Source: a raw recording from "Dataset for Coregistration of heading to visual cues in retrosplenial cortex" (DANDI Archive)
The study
Awake mice are head-fixed under a two-photon microscope inside an air-floated circular chamber with visual cues on its wall. A motor turns the chamber and the mouse walks along with the floor, so its heading relative to the cues changed while its head stays still. The authors ask how retrosplenial cortex aligns the sense of heading with visual landmarks.

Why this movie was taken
It is one of many recordings across mice and cue arrangements; nobody chose it for what it shows. Here identical cues are on opposite walls; whether the lights were on is not recorded. Male mouse SKKS088 (TITL-GCaMP6s, Slc17a7-Cre) expresses GCaMP6s, brighter when a neuron fires, in excitatory neurons; cell bodies and neuropil of retrosplenial cortex are imaged. One greyscale fluorescence panel, 1.82 µm per pixel, about 690 µm across. The clip is an excerpt of 180 frames over 53.7 s; each frame averages 3 raw frames (about 0.3 s), binned 2x2 and lightly smoothed, with fixed contrast and no motion or bleaching correction. The chamber is still until 3.8 s, then turns at about 20 degrees/s from 3.9 s to the end, returning to the starting heading at 22.1 and 40.3 s. The view may be rotated or mirrored.

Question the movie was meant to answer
Does the activity of individual neurons or neuropil change with chamber rotation or heading, and if so, when and where?

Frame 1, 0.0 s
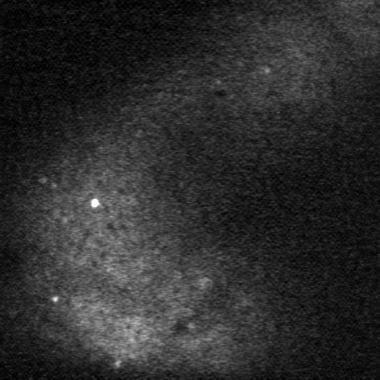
Retrosplenial cortex helps tie an internal sense of heading, supplied in part by head-direction inputs from the thalamus, to the landmarks the animal sees. Its excitatory neurons carry GCaMP6s here: spikes open calcium channels, calcium binds the sensor, and fluorescence rises within a few hundred milliseconds, then fades over a second or more. Cell bodies therefore report their own firing, while the haze between them sums many fine dendrites and axons, the neuropil.

The chamber is still, so this is the baseline before rotation. Most neurons appear quiet: few cell bodies rise above a dim neuropil, and small dark gaps in it are probably vessels or unfilled somata. One compact, soma-sized body (about 15 µm) is far brighter than its surroundings, with a weaker spot nearer the edge of the labelled tissue. Either could be firing, or could be a cell with constantly high calcium or sensor; only change over time will tell. The large dim regions probably reflect vessel shadow or uneven focus and expression rather than silence.

Because identical cues face each other, the view should repeat every 180°, about 9 s of turning. A landmark-driven cell could fire twice per revolution, a true heading cell once, and a movement-driven cell whenever the chamber turns.

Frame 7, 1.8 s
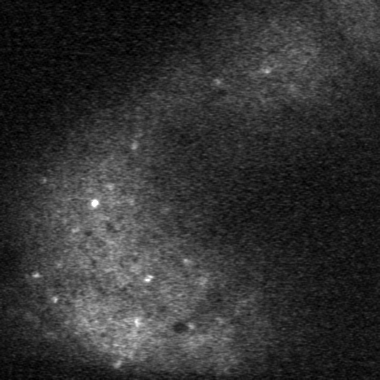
Retrosplenial neurons are firing while the chamber is still, so these events cannot come from a change in heading. One neuron about 60 µm from the brightest body lights up abruptly at 0.9 s and fades almost to background by 1.8 s. That fast rise and slower decay is what a brief burst of spikes produces, as calcium enters quickly and is then pumped out and released by GCaMP6s.

As it fades, a second group appears: one soma brightens from about 1.2 to 1.5 s, and by 1.8 s a compact elongated soma and several fainter cells, some hundreds of micrometres away, have joined it. The tissue hardly moves sideways, so such scattered, nearly simultaneous activity more likely reflects shared input, perhaps tied to arousal or a small posture change, than cells sliding into view.

The brightest body is not steady. Its signal falls substantially over these two seconds, with a small upturn at 1.8 s, which fits calcium left from earlier spiking better than chronic loading. The neuropil rises briefly by about 10% at 1.5-1.8 s, in the bright and the distant tissue alike, so many processes probably share this episode.

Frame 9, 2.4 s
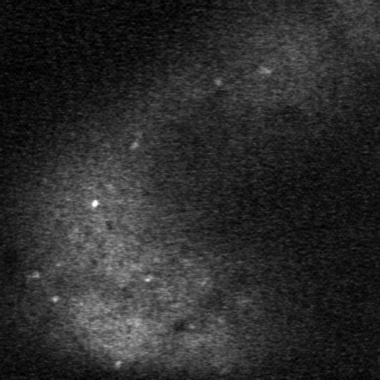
The scattered activity is subsiding, with the chamber still at rest, so this brief shared episode ends without any change in heading. The elongated soma loses about a quarter of its signal by 2.1 s and keeps falling at 2.4 s, while several fainter somata sink back into the neuropil.

This fading is compatible with calcium clearance alone. In other transgenic mice GCaMP6s signals halve in roughly 0.4-0.65 s after firing [PMC4177405], so a loss of a quarter in 0.3 s needs no focus change. The vessel-like gap keeps its contrast and the tissue does not shift sideways, although a small depth change cannot be excluded.

Other spots, including two near the edge of the labelled tissue, persist, so neurons leave the episode at different times. The brightest body continues its slow decline. The neuropil falls back by about 14% from its peak at 1.8 s, which fits a shared input that has ended.

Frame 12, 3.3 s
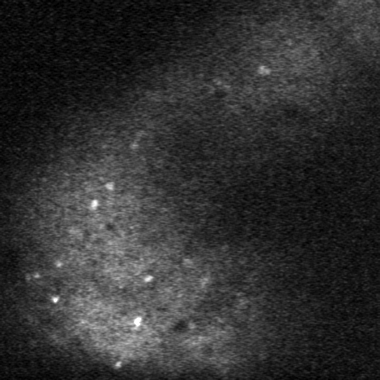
A neuron in the lower bright neuropil fires strongly before the chamber moves, so this response cannot be caused by rotation. Its soma is barely distinguishable at 2.4 s, appears at 2.7 s, becomes intense by 3.0 s and stays so at 3.3 s. This stepwise rise fits calcium building up over a burst of several spikes, with GCaMP6s integrating them.

Other cells follow different courses: a soma about 40 µm from the initially brightest body appears only at 3.3 s, when a cell by the tissue edge also brightens. Such staggered onsets suggest separate bursts more than one common drive, though arousal or posture could still bias many cells.

The elongated mid-neuropil soma dims further, then recovers by 3.3 s, probably by firing again. The initially brightest body is still losing signal and looks elongated at 3.3 s, probably because a weaker source beside it brightens: its neighbours have not moved. Neuropil climbs about 15% from 2.4 to 3.3 s, so a modest shared drive accompanies the bursts. Several cells will therefore enter rotation already elevated, so their later brightness alone will not show a rotation response.

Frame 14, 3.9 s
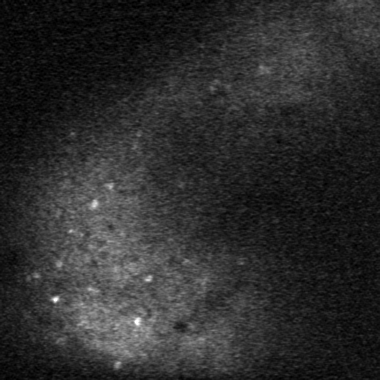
Some retrosplenial neurons are coming down from their bursts as the chamber starts to turn, so this frame marks the onset of rotation rather than a response to it. The decline begins before any movement: the body that was brightest at the start has by 3.6 s lost more than half its original signal, the elongated mid-neuropil soma that recovered at 3.3 s is lower at 3.6 and 3.9 s, and the cell about 40 µm from the brightest body also weakens. With spiking reduced, calcium is probably being cleared and GCaMP6s is releasing it.

Two faint, small spots appear at 3.6 s and remain at 3.9 s, so activity is shifting between cells rather than stopping. The lower soma that burst at 3.0 s and a bright soma near the tissue edge barely change.

The neuropil also falls back by about 10% from 3.3 to 3.9 s, which fits weaker shared input. At about 20°/s, heading has changed by only a few degrees at most, and the sensor needs time to rise, so any heading or rotation signal should emerge in later frames.

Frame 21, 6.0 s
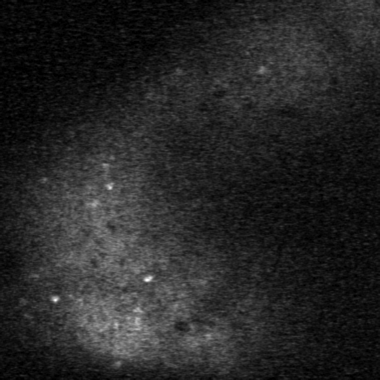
Within the first second of rotation, some retrosplenial neurons increase their firing while others decline, so there is no uniform response to turning. The soma about 40 µm from the initially brightest body, already modestly active, and the elongated mid-neuropil soma both brighten sharply by 4.5 s and hold near their peaks until about 5.4 s. The first then fades over about a second, as expected for GCaMP6s after a burst, while the second stays bright longer. A cell beside the vessel-like gap and another at the upper border of the bright neuropil jump at 4.5 s too. The tissue shifts by 2-3 µm at 4.2 s, just before these onsets, so the mouse probably moves as the floor starts. The timing fits a response to movement onset, visual motion or arousal, but one onset among spontaneous bursts cannot establish which.

Two bright somata decline. The initially brightest body steps down by 4.8 s, continuing a fall that began before rotation, which makes chronic calcium loading unlikely. The lower soma that burst at 3.0 s loses about half its signal between 4.8 and 6.0 s as a weaker spot about 20 µm away appears.

Neuropil lifts about 4% around 4.5 s, then falls about 15% by 6.0 s. Background light outside the tissue also drops by a third as rotation begins, so only part of that fall is neural. Heading has changed by only about 40°, so tuning awaits later passes.

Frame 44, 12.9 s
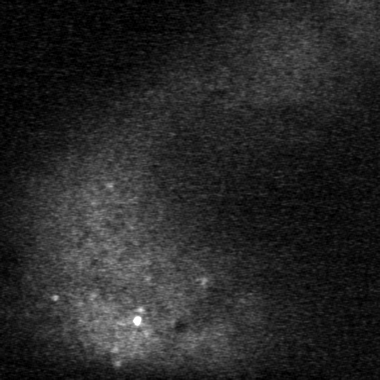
Activity passes from one set of retrosplenial neurons to another as heading sweeps from about 40° to 180°. The soma about 40 µm from the initially brightest body peaks again near 7.2 s, then weakens sharply by 8.4 s, while the elongated mid-neuropil soma that was bright at 6.0 s fades over about two seconds. The lower soma, only modestly active until 9.6 s, becomes intense by 10.5 s (about 130°) and stays near its maximum from 12.0 to 12.9 s. GCaMP6s would have decayed appreciably over this time, so the cell probably keeps firing. A neighbour about 20 µm away and a cell above the vessel-like gap join by 11.7 s, as the soma near the tissue edge dims.

The gap stays recognisable and neighbours change in opposite directions, so focus drift alone is unlikely. Neuropil shows no matching rise. The sequence could reflect heading tuning or spontaneous bursts: a landmark-driven lower cell should return near 20 s, a heading cell near 29 s. Its earlier burst, with the chamber still, already speaks against narrow tuning.

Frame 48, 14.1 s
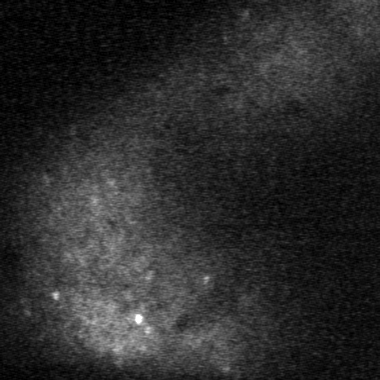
A small cluster of retrosplenial neurons stays active as heading passes from about 180° to 204°, but tissue movement now shapes much of what they appear to do. The dominant lower soma remains bright throughout, implying continued firing. Its neighbour 20 µm away flares to a peak at 13.2 s and is lost by 14.1 s, while another on its opposite side brightens by 13.5 s, then drops after 13.8 s. A further soma is distinct only at 13.8 s. The last losses amount to about half the signal in 0.3 s, faster than the 0.4-0.65 s half-decay typical of GCaMP6s in transgenic mice [PMC4177405], and the somata and vessel-like gap shift together by up to 8-9 µm at 13.8 s, so cells have probably left the focal plane. The soma near the tissue edge brightens over 0.6 s, plausibly a burst, but its later dimming shares that caveat.

Neuropil brightens by about 10% by 14.1 s, from shared input or the same shift.

If visible, the cues now repeat the view from rotation onset, yet no strong burst returns in the upper or middle neuropil. This weakly favours an onset response or spontaneous firing there over landmark tuning.

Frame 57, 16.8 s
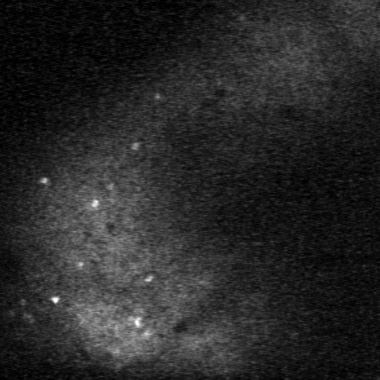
A new group of retrosplenial neurons fires together as heading passes about 205-220°, just after the tissue shift at 13.5-14.1 s, while the lower soma begins to weaken. The elongated mid-neuropil soma rises from 14.4 s and is intense by 14.7 s. The initially brightest body lights up again, and beside it a second source about 9 µm away rises first, at 14.4 s; these are probably two overlapping cells. A left-margin cell joins by 15.0 s, and a soma about 110 µm from the upper pair by 15.3 s. Most stay bright until about 16.2 s, then weaken, fitting bursts followed by GCaMP6s decay. The lower soma holds until about 16.2 s and is down by roughly a quarter at 16.8 s.

The shared dimming coincides with the tissue sliding back about 3 µm, so refocusing contributes. Yet several cells remain brighter at 16.8 s than at 12.9 s in nearly the same plane, so real spiking took place. The soma near the tissue edge strengthens by 16.2 s. Neuropil is about 15% above its 12.9 s level at 14.7 s, then falls back.

Only the elongated soma repeats its early burst roughly 180° later; the other early cell barely lifts. Activity near 23-24 s would support landmark tuning. A movement of the mouse, recruiting many cells, explains the group equally well.

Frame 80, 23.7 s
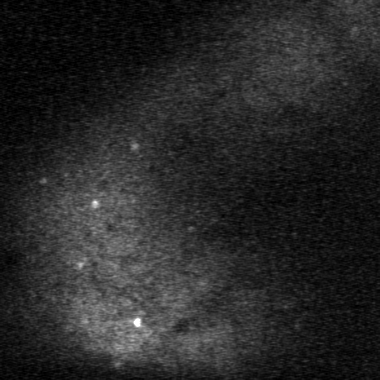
Retrosplenial activity concentrates again in the lower soma as heading goes from about 240° through the starting heading to about 30°. The neuron dips to about half near 17.4 s, is bright again by 18.0 s and stays intense to 23.7 s, so it probably keeps firing for seconds. Its return includes the predicted time near 20 s, as landmark tuning would, but starts earlier and lasts so long that persistent firing fits better.

A neighbour about 30 µm away flares at about 20.4 s and is largely gone by 22.5 s, a brief burst followed by calcium clearance. The soma near the tissue edge fades over several seconds. The upper soma dims, peaks near 21.3-21.6 s, just before the starting heading, and is weakening by 23.7 s. Two more cells, one about 110 µm away and one beyond the upper border of the bright neuropil, brighten near 22.8 s.

The elongated mid-neuropil soma stays near background from 21 to 23.7 s. It burst about 10° and 210° into the turn, so its silence on this pass argues against a simple twice-per-turn landmark response. Neuropil shows no clear matching rise, and the tissue is nearly still, so this is mainly cell-specific activity.

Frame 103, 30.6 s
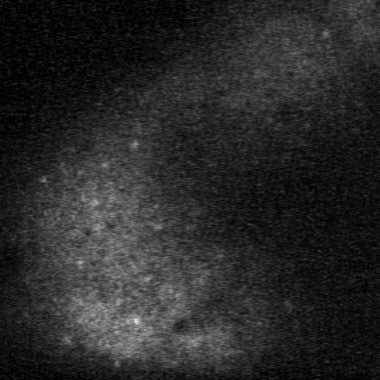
The lower retrosplenial neuron winds down its long active period as heading goes from about 30° to 170°, which argues against stable heading tuning. It stays intense at 24.9 s, weakens by 26.1 s, partly recovers from 27.3 to 28.2 s, then fades to roughly half or less of its peak display signal by 30.6 s. At the matching headings of the first revolution, it was brightening towards its maximum. A strict heading cell should have repeated that rise around 29-31 s. Persistent firing that slowly lapses, perhaps with arousal or network state, now fits better, though one repeat cannot exclude weak tuning.

The upper soma flickers at a moderate level, including a small recovery near 28.5 s, and is nearly lost by 30.6 s. It dims and recovers partly in step with a soma below it, so small depth shifts or shared input probably contribute. The elongated mid-neuropil soma, quiet since about 21 s, fires a small burst near 29.1 s, about 140° into the turn, a heading unrelated to its two earlier onsets. A cell about 40 µm below the upper soma starts to rise near 30 s. Neuropil fluctuates by only a few per cent.

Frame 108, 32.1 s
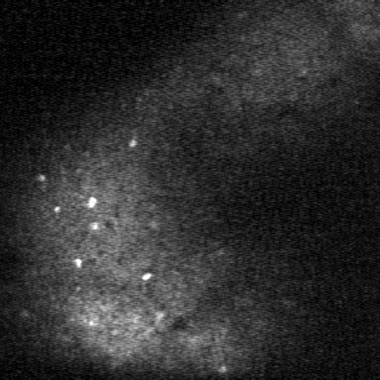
Retrosplenial excitatory neurons break a quiet spell with a burst of shared firing as heading passes about 190-200°. The lower soma sinks into the neuropil by 31.5 s, ending its long active period, and few other cells then stand out, although a cell 40 µm below the upper soma has been climbing since about 30 s. By 31.8 s the elongated soma in the middle of the bright neuropil is intense, and the upper soma and a small neighbour toward the tissue margin are rising. Another cell becomes intense only at 32.1 s, as the upper soma strengthens further. The tissue starts to shift, by 2-4 µm, as the burst begins, so refocusing may help reveal cells, but the staggered onsets and large rises point to real spiking.

The neuropil rises about 15%, in bright and dimmer tissue alike, far less than the somata. Many processes therefore share the episode, while strong somatic firing remains sparse.

The group at 14.4-15.0 s fired at roughly 205-220°, also just after a tissue shift, so this is close to one revolution later, though slightly early. Weak heading tuning regains support; without a matching burst near 23 s, twice-per-turn landmark tuning does not. The shift makes movement or arousal an equally good common cause.

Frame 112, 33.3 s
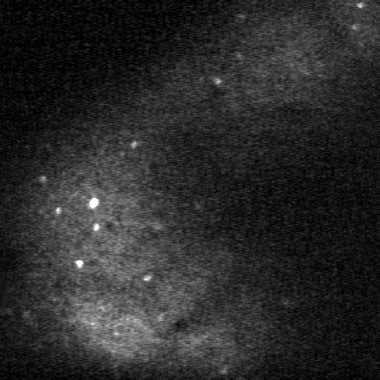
The shared burst spreads to more distant retrosplenial neurons while some early participants wind down, as heading goes from about 200° to 222°. The upper soma keeps brightening to about 32.7 s and stays intense, so its spikes probably continue to add calcium. The cell about 40 µm below it peaks near 32.4 s, then weakens, and the elongated soma in the middle of the neuropil fades steadily over the second, as expected once firing slows and GCaMP6s releases calcium.

Meanwhile a cell about 320 µm away in the dimmer tissue emerges by 32.4 s and is clear by 32.7 s. Another, about 600 µm away, brightens with it, and its neighbour joins by 33.0 s. This dimmer region therefore contains responsive neurons.

The tissue is displaced by about 6 µm at 32.7 s and is back by 33.3 s. The upper soma remains several times brighter there than it was in the same position at 31.2 s, so its rise is firing rather than refocusing. The neuropil falls about 8% by 33.3 s. That soma is again bright near 210-220°, supporting possible heading tuning, but such widespread recruitment around a tissue movement fits arousal or movement equally well.

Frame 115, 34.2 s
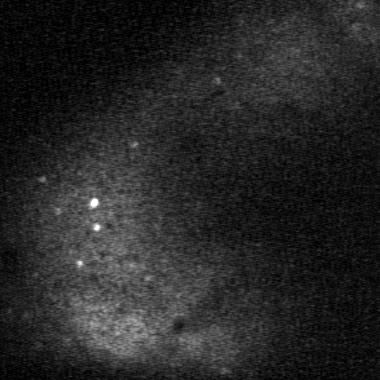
The shared burst is ending in most retrosplenial participants while a pair of neighbours stays active, as heading goes from about 222° to 239°. The elongated soma in the middle of the neuropil fades steadily to a trace, a small cell toward the tissue margin does the same, and a soma about 110 µm from the upper one weakens mainly by 34.2 s. Gradual decline over about a second fits firing that has stopped, with calcium cleared and GCaMP6s releasing it. The farthest cell instead drops abruptly at 34.2 s, so a small depth shift may add to its loss.

The upper soma and its neighbour about 40 µm away remain intense. The neighbour has not kept declining as it seemed to at 33.3 s, so it probably fired again, although saturation could hide changes in the upper cell.

The neuropil does not rise, so what persists is cell-specific. In the first revolution the upper group weakened after about 240°. A similar fall soon would favour tuning, whereas prolonged activity would favour slow state-dependent firing.

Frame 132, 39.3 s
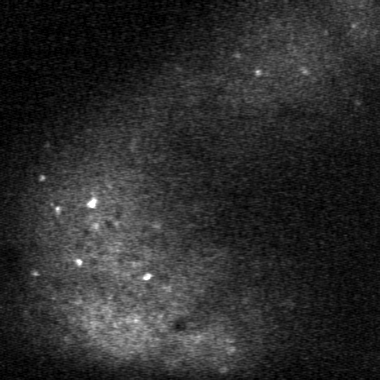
The upper site in the bright neuropil stays bright well past 240°, but not through one neuron alone, as heading goes from about 240° to 340°. Its main body declines by roughly half between 34 and 37 s, while a second source about 9 µm away brightens from 36.3 s and dominates by 39.3 s. Nearby somata and dark gaps do not move, so these are probably two overlapping cells, although one soma seen at changing depths is possible. The main body therefore does fall after 240°, as the first turn predicted, but slowly and never to background, which allows broad heading preference or slow, state-dependent firing. The cell about 40 µm away is strongest near 35.1 s, stays bright until 38.4 s, then falls to about half by 39.3 s.

The elongated mid-neuropil soma, silent by 36.0 s, reappears from 36.3 s and strengthens to 39.3 s, fitting a new burst. Its two onsets lie only about 95° apart, which does not fit a 180° landmark repeat. The soma 110 µm from the upper one dims and recovers, a cell at the left margin brightens from 35.4 s, another nearby by 38.4 s, and several cells in the dimmer tissue by 37.5 s.

Neuropil fluctuates only slightly until 39.3 s, when it jumps about 15% as several cells brighten and the tissue shifts by 2-3 µm: another shared episode is starting.

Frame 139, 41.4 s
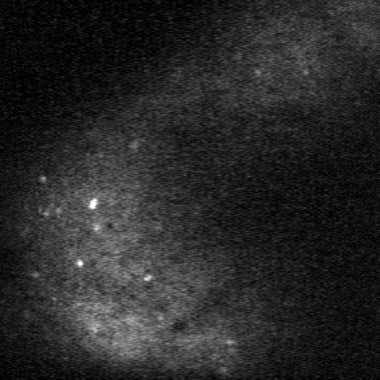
Retrosplenial neurons fire in a shared burst just before the starting heading, then several wind down as the chamber passes it, from about 340° to 20°. From 39.3 to 40.2 s the elongated mid-neuropil soma, the upper site, the soma 110 µm below it, two left-margin cells and cells in the dimmer tissue are bright together. Neuropil peaks about 25% above its 39.0 s level, and the tissue shifts by 2-3 µm at the onset. No such burst came at this heading one turn earlier, so movement or arousal explains it better than heading.

The elongated soma stays intense until 40.2 s, then weakens steadily, losing roughly a third of its signal by 41.4 s, as expected when a burst stops and GCaMP6s releases calcium. This soma also rose soon after rotation began, and it is now falling near the headings where it first rose. That argues against heading tuning and leaves movement onset or arousal as likelier causes of the first burst.

The upper site stays bright throughout, mostly through its second, adjoining source, so firing probably continues. The cell 40 µm away, dim at 39.3 s, recovers by 39.9 s and fades again. Cells near the left margin and in the dimmer tissue also fade, together with the neuropil.

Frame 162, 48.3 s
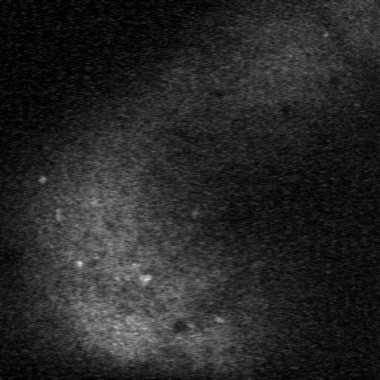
The upper retrosplenial site ends an active period of about twelve seconds while other cells take over, as heading goes from about 20° to 160°. It is still bright at 42.6 s, weakens by 43.8 s and is a trace by 45.9 s, a gradual loss that fits falling spike output and GCaMP6s releasing calcium. Its main body was active from roughly 190-210° through the starting heading on both turns. Near 90-170° it was quiet on the first turn, weakly active on the second and is quiet now. Broad heading tuning therefore deserves weight, though slow state changes could coincide with the turn.

The soma 110 µm away strengthens by 42.6 s, stays bright with short dips until 47.1 s and drops by 48.3 s. A cell near the left margin jumps at 45.0 s, peaks at 45.3 s and then declines over about three seconds, the course of a single burst. Neuropil lifts about 10% at 44.7-45.0 s.

The elongated mid-neuropil soma, nearly silent by 43.8 s, returns by 47.1 s, near 135°. Its onsets since 31.8 s follow no consistent heading, favouring irregular bursts. Neuropil shows no sustained change.

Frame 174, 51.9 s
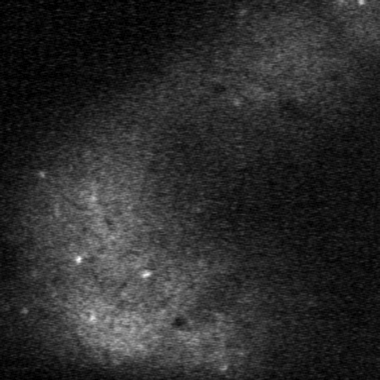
Two retrosplenial neurons in the bright neuropil keep firing as heading goes from about 160° to 230°, and several others appear only at the end. The elongated soma strengthens by 48.9 s and stays bright for about three seconds, implying repeated spikes. The soma 110 µm from the upper one recovers from its drop, peaks near 49.2-49.5 s, then settles lower, so its earlier loss was not the end of its activity.

The upper soma shows only a weak lift near 49 s and is faint at 51.9 s. One turn earlier it was already intense by about 200-220°, so the broad heading tuning I favoured at 48.3 s loses support.

By 51.9 s a soma in the lower neuropil, about 80 µm from the one that dominated earlier, and cells near the tissue margins emerge, including one about 600 µm from the bright pair's region. The tissue has shifted about 8 µm, so refocusing may reveal them, although shared recruitment by arousal or movement could contribute. Neuropil rises about 10%.

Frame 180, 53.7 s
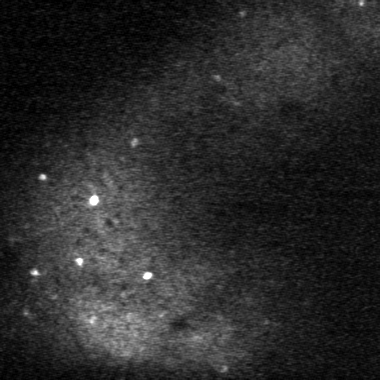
Retrosplenial neurons fire in another shared burst as heading goes from about 230° to 265°, and the upper soma finally joins. The tissue is displaced by up to 11 µm at 52.2 s and has mostly returned by 52.8 s, so a movement of the mouse probably accompanies the burst. The upper soma is faint at 52.5 s, rises at 52.8 s and is intense from 53.1 s, near 250°. A left-margin cell begins at 52.5 s and flares at 52.8 s, when thin processes about 70-100 µm long briefly appear, one reaching its soma. These are probably neurites filling with calcium; their quick fading fits fast clearance from thin branches, or loss from focus as the tissue shifts.

The elongated soma and the cell 110 µm from the upper one stay bright and strengthen, while more distant cells emerge by 53.1 s. The neuropil is already about 14% above its 51.3 s level at 52.5 s and eases as the somata peak, so its lift goes with the displacement more than with the strongest firing.

I discounted the upper soma's tuning too soon at 51.9 s: it starts near 210°, 190° and 250° on successive turns. That suits loose heading preference better than a twice-per-turn landmark response, but each onset comes within about a second of a tissue displacement, so movement or arousal is an equally good explanation.

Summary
Retrosplenial excitatory neurons combine thalamic heading signals with vision and movement. Spikes admit calcium, GCaMP6s brightens, then fades over about a second. Here strong activity is sparse and moves between cells, over a neuropil that lifts briefly with shared bursts.

Before rotation (0-3.8 s), neurons already burst. The upper soma is brightest at 0.0 s and declines from then on, so it is not constantly loaded. The lower soma fires at 3.0 s and falls between 4.8 and 6.0 s. Other cells, including the elongated mid-neuropil soma, rise around 4.5 s, soon after turning begins. The lower soma then dominates, with interruptions, from about 10 to 29 s and falls silent. Groups fire together near 15 s, from 31.8 s, near 39.5 s and near 53 s. The upper site stays bright from about 32 to 43 s, but contains two sources about 9 µm apart, probably overlapping cells, that take turns.

Each of these bursts, and the one at rotation onset, begins during or within about a second of a tissue displacement of 2-11 µm. The mouse probably moved. Refocusing adds to some changes, but cells stay several times brighter after the tissue has returned, so much is real spiking.

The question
Partly. Individual cells clearly change during rotation, but only one shows plausible heading dependence. The upper soma's main body is bright at the starting heading (0.0 s), weak near 40° (6.0 s), bright from about 15 s to 24 s, from 32 s to about 43 s and from 53.1 s, with onsets near 190-250°. This once-per-turn pattern suits broad heading preference better than a 180° landmark repeat, but the displacements preceding those onsets fall at similar headings, so heading and movement cannot be separated. The lower soma does not repeat on the next turn and had fired at rest, and the elongated soma starts at scattered headings. In rats exploring a twofold-symmetric space, only about 8% of retrosplenial cells were bidirectional [PMC9761682], so seeing none here is unsurprising.

Neuropil rises 10-25% for about a second with shared bursts, in bright and dimmer tissue alike. It is roughly 10% lower after 6 s than at rest, partly because background light drops as rotation begins; other recordings show no consistent fall. A burst at rotation onset also appears in three of four other recordings viewed, two of them from other mice, so that response is probably real. With under three turns and no arousal or movement record, heading tuning remains unproven.

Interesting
1. Single neurons stay active for about ten seconds, far beyond GCaMP6s decay (half-decay about 0.4-0.65 s in transgenic mice [PMC4177405]). This could reflect recurrent persistent firing, sustained input or slow state changes. I am confident in the long signal, less in its cause. Simultaneous electrophysiology and pupil tracking, in stationary and turning mice, would help.

2. Sparse cells hundreds of micrometres apart brighten together near 15, 32, 39.5 and 53 s, with a smaller neuropil rise, around tissue displacements. Cell onsets cluster around displacements in all four other recordings too. Movement-linked arousal is a good candidate: cholinergic and noradrenergic axons across dorsal cortex track movement and arousal [PMC10238096]. Confidence in the timing is high, but refocusing contributes. Video of the body and pupil with multi-plane, motion-corrected imaging at several rotation speeds would separate heading-locked from movement-locked events.

3. Thin processes about 70-100 µm long appear briefly at 52.8 s, one reaching a flaring left-margin soma. They may be dendrites filling with calcium during a strong burst. Confidence is low, because the tissue was moving. Fast volumetric imaging with a calcium-insensitive structural label would distinguish calcium entry from movement.

